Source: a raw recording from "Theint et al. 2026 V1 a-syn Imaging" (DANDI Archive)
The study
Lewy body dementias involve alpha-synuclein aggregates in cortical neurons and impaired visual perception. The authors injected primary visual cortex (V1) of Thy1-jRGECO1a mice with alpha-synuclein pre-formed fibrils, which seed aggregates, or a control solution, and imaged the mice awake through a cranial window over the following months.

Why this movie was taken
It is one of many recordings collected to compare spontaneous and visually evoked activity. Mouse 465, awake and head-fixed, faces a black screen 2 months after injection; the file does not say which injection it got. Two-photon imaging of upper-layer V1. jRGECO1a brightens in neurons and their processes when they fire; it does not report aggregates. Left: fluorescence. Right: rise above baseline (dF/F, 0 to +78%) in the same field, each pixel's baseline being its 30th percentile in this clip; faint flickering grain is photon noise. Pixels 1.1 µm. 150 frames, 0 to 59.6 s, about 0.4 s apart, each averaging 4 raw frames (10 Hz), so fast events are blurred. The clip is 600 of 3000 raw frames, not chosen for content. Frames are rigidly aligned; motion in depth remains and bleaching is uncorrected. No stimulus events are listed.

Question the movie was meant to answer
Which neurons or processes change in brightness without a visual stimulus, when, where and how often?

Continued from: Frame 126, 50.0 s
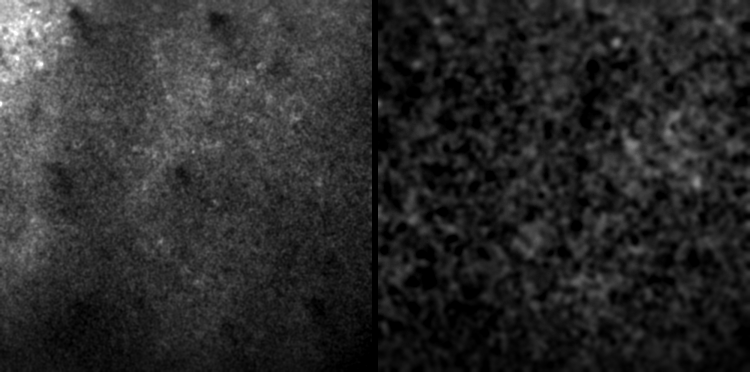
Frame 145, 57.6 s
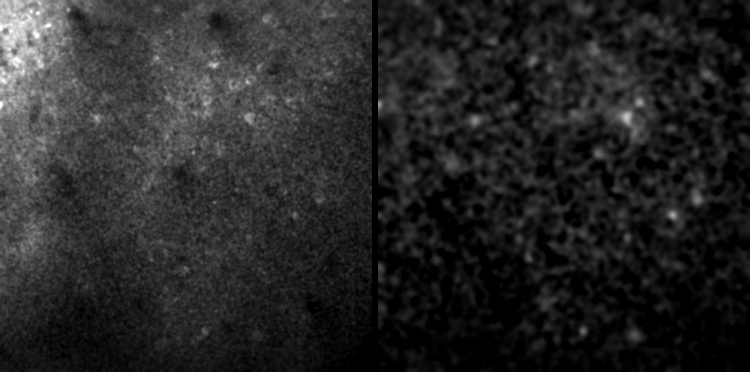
Several neurons fire in overlapping bursts around one shared rise, then sporadically against a quieter field. As the rise peaks at 50.4 s, the distant soma active at 47.2 to 48.4 s and another far-side soma are strongly raised for two frames, and the longer-lasting patch soma joins them by 50.8 s. All three drop by 51.2 s.

The most active compact soma then fires from 51.2 to 51.6 s and is near baseline by 52.4 s with its profile still visible, which fits calcium clearance. A soma nearby, raised at 47.2 s, is raised again at 51.2 s and flickers up at 53.2, 54.4 and 56.4 s, the last lasting until about 57.2 s. It keeps returning in the same place, so repeated brief firing is likely. A ring-shaped neighbour peaks at 51.6 s, dips, and peaks again at 52.4 s before falling silent.

A soma just below the patch rises at 50.8 s, is strong at 51.2 s and near baseline at 51.6 s; it brightened in the same place at 32.0 and 38.8 s, so recurrent short bursts fit. At 57.6 s, a soma that fired at 30.4 and 31.6 s brightens within a diffuse halo, perhaps local neuropil, as a weak shared rise returns.

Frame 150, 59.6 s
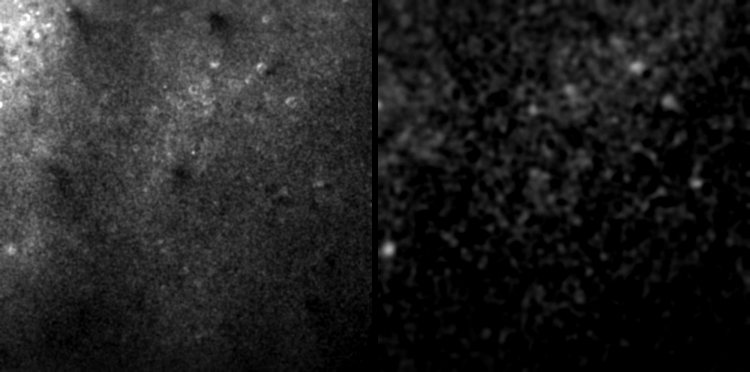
Two somata away from the bright patch probably fire brief bursts together. At 58.0 s one nears the top of the dF/F scale and the other reaches about 70% of it, as the surrounding field falls. The first, the ring-shaped cell that fired at 51.6 and 52.4 s, dims in place by 58.4 s and is near baseline by 58.8 s with its profile still present. The other weakens stepwise to near baseline by 59.2 s. Both decays fit calcium clearance, and shared input could explain the coincidence. The haloed soma falls to a weak signal by 58.0 s, which also fits the end of a short burst.

The field is near baseline at 58.8 and 59.2 s, then rises weakly. A structure below the patch, raised several times before, is strongly raised at 59.2 and 59.6 s, so it is probably firing again, but the clip ends before its decay. The vessel-side soma brightens modestly at 59.6 s.

Across the minute, the securest activity is scattered somatic firing in short bursts, with a minority of cells recurring many times. Whether alpha-synuclein altered that pattern cannot be judged here.

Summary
Pyramidal neurons in upper-layer V1 brighten when spikes admit calcium that binds jRGECO1a, then dim as pumps and buffers clear it. In other Thy1-jRGECO1a mice the V1 signal halves in 0.11 to 0.18 s (PMC6181368), so a burst can largely vanish between frames. Without a stimulus, recurrent, thalamic and arousal-related input probably drives this firing. Most bursts last one or two frames (0.4 to 0.8 s); a few continue for 1 to 2 s. Activity is concentrated in cells that recur. One compact soma fires near 8.0 s, repeatedly from 11.2 to 15.2 s, then at 21.2, 30.4, 40.8, 46.8 and 51.2 s. A soma beside a vessel fires at 9.2, 11.2, 20.0, 25.2 and 34.8 s. A patch soma fires at 3.6, 12.4, 16.4, 21.2, 26.4 and 50.8 s. Others have single clear bursts, such as one at 8.8 s. Field-wide rises of about 15 to 25% recur (near 1.2, 3.2, 8.0, 13.6, 21.2 to 22.4 and 47.6 s) and usually carry several active somata. They probably reflect shared neuropil input. Their falls are compatible with calcium clearance, vessels and resting profiles stay in place, and so depth motion is probably a minor contributor, though this clip cannot exclude it.

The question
The movie answers this largely. Outside the saturated core of the patch, about 70 sites brighten at least 30% above their surroundings at some time; about 30 do so more than once and 17 three times or more. No site dims by as much, which would be expected if resting cells often left focus. Event times are listed above; the busiest cell has roughly ten bursts in the minute, most sites one. The two strong signals at 0.0 s fade in place over about a second and count as events. Dim cells with almost no resting outline can be seen only when active, so a missing outline is not evidence of refocusing. Dendritic firing is not established: the thin lines at 49.6 s show little dF/F rise. Any effect of alpha-synuclein cannot be judged from this clip.

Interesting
1. The compact soma and its vessel-side neighbour may share input. Their signals correlate (0.33, against a chance upper limit near 0.17), mainly from 11.2 to 12.0 s and at 21.2 s. Yet the first fires alone at 13.2 to 15.2, 30.4, 40.8 and 46.8 s, and the second alone at 20.0, 25.2 and 34.8 s. Occasional common drive is likelier than tight coupling. Confidence is low to moderate. Test with the full 3000 frames and fast volumetric imaging.

2. Bursts begin more often when the field is high. Of 127 onsets in the 26 best-tracked sites, 59 fall in the brightest third of frames and 22 in the dimmest, suggesting somata join a shared state, perhaps arousal. A minority fire while the field is low (25.2, 35.2 and 58.0 s). Confidence is moderate, because common motion could also lift both. Record pupil, running and local field potential with a calcium-insensitive reference marker.

3. The corner patch stays bright at rest and holds many ring-like somata, of which three fire repeatedly. The imaging plane may be tilted, meeting layer 2 there and sparser layer 1 elsewhere; higher expression or resting calcium is also possible. The same corner is bright in this mouse a month earlier, so it is not momentary activity. Confidence in tilt is low to moderate. A z-stack would test tilt; a structural marker and calcium-lifetime imaging would separate the others.

